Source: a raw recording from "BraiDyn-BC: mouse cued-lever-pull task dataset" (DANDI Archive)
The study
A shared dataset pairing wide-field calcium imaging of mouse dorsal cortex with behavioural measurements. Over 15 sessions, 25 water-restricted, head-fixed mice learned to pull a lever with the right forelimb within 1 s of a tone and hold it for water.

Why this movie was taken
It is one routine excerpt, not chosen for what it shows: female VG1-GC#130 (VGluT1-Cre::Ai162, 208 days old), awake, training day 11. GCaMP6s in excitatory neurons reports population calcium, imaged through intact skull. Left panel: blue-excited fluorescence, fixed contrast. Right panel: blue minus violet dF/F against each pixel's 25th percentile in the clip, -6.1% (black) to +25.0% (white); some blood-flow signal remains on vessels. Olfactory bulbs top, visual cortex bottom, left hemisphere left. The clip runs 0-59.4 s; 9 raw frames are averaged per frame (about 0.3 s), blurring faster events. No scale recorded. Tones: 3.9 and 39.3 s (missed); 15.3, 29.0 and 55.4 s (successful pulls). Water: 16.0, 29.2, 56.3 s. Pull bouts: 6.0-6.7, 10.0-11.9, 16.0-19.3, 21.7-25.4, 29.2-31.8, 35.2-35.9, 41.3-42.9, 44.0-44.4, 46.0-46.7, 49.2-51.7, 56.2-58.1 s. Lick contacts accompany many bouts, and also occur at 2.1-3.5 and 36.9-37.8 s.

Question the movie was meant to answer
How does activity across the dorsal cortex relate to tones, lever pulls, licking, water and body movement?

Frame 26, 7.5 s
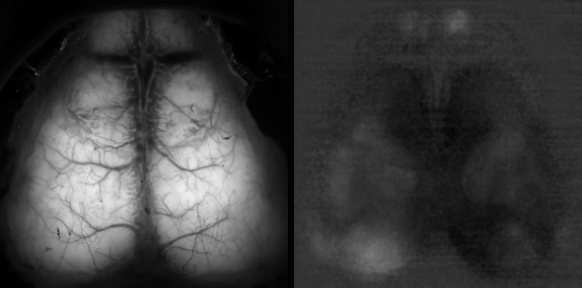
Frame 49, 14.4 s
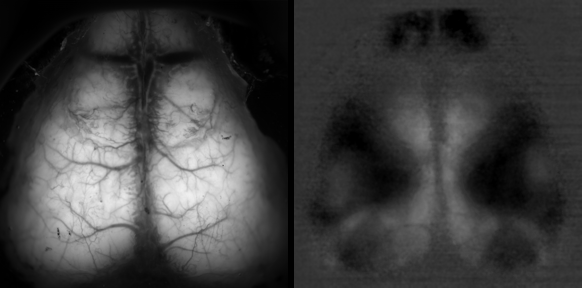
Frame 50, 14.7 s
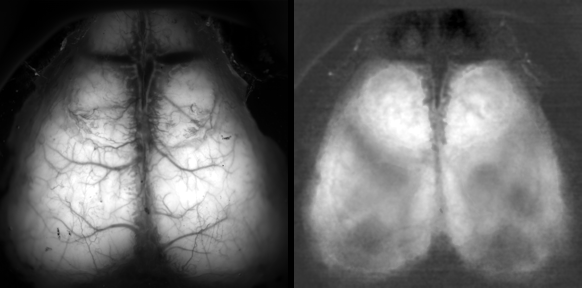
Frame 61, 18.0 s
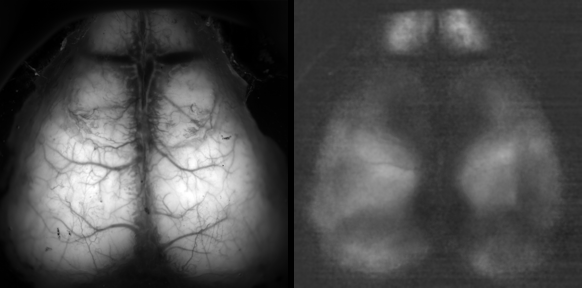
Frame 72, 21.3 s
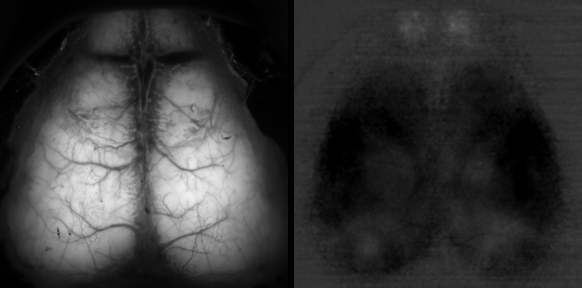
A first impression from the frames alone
Abrupt bilateral frontal bursts come at or just before lick onset, including bouts without a tone or water. Seen: frontal cortex jumps within one or two averaged frames at 1.8, 14.7, 21.6, 45.6-45.9 and 48.9 s, with the bulbs low at 14.7, 21.6, 45.6-45.9 and 48.9 s. From the logged times, each is within about half a second of a lick onset. Inference: orofacial preparation or an arousal burst is likeliest. Other lick bouts, such as 36.9 s, lack the frontal burst, so it may mark only self-initiated bouts or bouts starting from stillness. Established: interictal-like events occur in some GCaMP6 lines, and fluorescence alone cannot exclude them.

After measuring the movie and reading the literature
One mouse's frontal cortex flashes before licking
In one mouse, the front of both brain hemispheres six times lit up in a large, abrupt flash just before or as the tongue reached the spout, five of them without a tone at that moment, and calcium imaging alone cannot say whether this is strong normal movement-starting activity or an abnormal synchronous discharge known from some calcium-sensor mice.

First, what could not be tested: no electrical recording, tongue video or unaveraged data were available, so the cause of these bursts and their exact order with tongue movement stay open.

Licking in mice is started by frontal and tongue-jaw motor cortex, where some neurons peak before uncued lick bouts. Are these frontal bursts that ordinary signal?

They are real. In the main movie frontal cortex of both hemispheres jumps by 16-24% within two frames four times, and by 14% once. Image shift is at most 0.04 pixel and the violet component is about a tenth as large. Averaging can only blunt such events.

They come with licking. All 5 of 5 precede a spout contact by 0.1-0.4 s; shifting gives 1.2 matches. Because quiet periods usually end in licking, I repeated the test in quiet frames only: 6 of 6 rises over 15% in this mouse's three movies still match, p=0.001. Four of the six fall in bins ending by the contact, two share its bin. At lower thresholds the link loosens: 18 of 21 match, two main-movie rises have no lick nearby, and 4 of 26 follow the contact. Pulls often start too, so lick and pull are not fully separated.

Stillness helps but is not enough. Larger rises follow stiller periods on the load sensor (rho -0.49, n=37), yet three similarly quiet bouts rose only 2-4%.

The large bursts belong to one mouse: four on day 11, two on day 4 (one with a tone, one broader), none on day 7, and none in three other mice. A modest lick-onset rise is seen in 5 of 6 movies; mouse 129 lacks it as a rule.

I favour strong, synchronous recruitment of motor cortex with arousal at movement start (about 50%). Against it, larger bursts were not followed by more movement (rho 0.17), and five of the six are narrow outliers. The main rival is an interictal-like discharge (about 38%): Steinmetz and colleagues recognise these by the same large, brief, bilateral, frontal-lateral signature. Against that are the low rate, the variable pattern and the locking to licks. The source paper says its animals showed no such events and cites a supplementary figure I could not see; this mouse deserves checking.

Frontal activation with licking is known. What is left as new is narrow: large bursts tied to lick onset in one VGluT1-Cre::Ai162 mouse. Limits: six large events, one-minute excerpts, thresholds set after viewing, 0.3 s bins.

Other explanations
1. Interictal-like synchronous discharge of the kind known in GCaMP6 mice, about 38%. FOR: over 20% dF/F, narrow, outlying on prominence-width, bilateral, frontal-lateral weighted, 1 of 4 mice, the features Steinmetz et al. use; reporter carries tTA2; not followed by larger movement. AGAINST: narrow events 4, 1 and 0 per one-minute clip, below their 0.1-0.5 Hz; pattern varies between events; 6 of 6 locked to licking; the authors report no such activity. The deciding test, ECoG, cannot be run.
2. Quiet-state synchronous event in a medial-visual network, then arousal and movement, about 10% as sole cause. FOR: brief medial/visual events also occur in mouse 129, e.g. 34.5 and 39.3 s, 10-15 s from the next lick. AGAINST: frontal rises there are 7% or less.
3. Tone response: excluded for the five main-movie onsets (none has a tone in the preceding 2 s); not for day 4 at 3.9 s.
4. Motion, blood flow, display or averaging artefact: not supported.
5. Chance: unlikely, though with 4-6 events and post hoc thresholds.
6. Pull rather than lick: not cleanly separable; 3 of 5 within 0.6 s of a pull.

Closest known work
NEAREST: PMC5604087 (opened; Steinmetz 2017): large, brief, bilateral, frontal-lateral events in GCaMP6 mice, scored by prominence and width; 1 of 5 Slc17a7-Cre;Camk2a-tTA;Ai93 mice had them. Same: signature and scoring. Differs: higher rate, other reporters (no Ai162 row in the incidence table), LFP proof. LEFT AS NEW: similar-looking events tied to lick onset, in one VGluT1-Cre::Ai162 mouse.
PMC7332290 (opened): widefield frontal signals with licking and body movement, including early unrewarded licks. Differs: discrete bursts not described in the passages read.
PMC10255067 (opened): ALM units in spontaneous licking; a third of pyramidal neurons peak before bout onset. Differs: single units.
PMC8285666 (opened): lick-initiation modulation in the 200 ms before licks in wM2, ALM and tjM1. Differs: cued delayed task.
PMC10120783 (opened): widespread activation at spontaneous locomotion onset. Differs: locomotion.
PMC12307678: source (opened). PMC6086366 (Ai162 line) could not be opened.

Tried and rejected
Stillness as a sufficient explanation: not sufficient by lick/pull-free time, but supported as a contributor by the load sensor. Larger bursts lead to larger movement: not found. Motion, haemodynamic and display causes: not supported. Tone as cause in the main movie: not supported. A lick-onset frontal rise in every mouse: my first draft claimed this; mouse 129 does not show it reliably. Day 4's 27.6 s burst as a member of the narrow group: no, it is broader. Generality: the same detector finds no large frontal burst in three other mice, though it finds their brief visual events. An Ai162-specific report: not found.

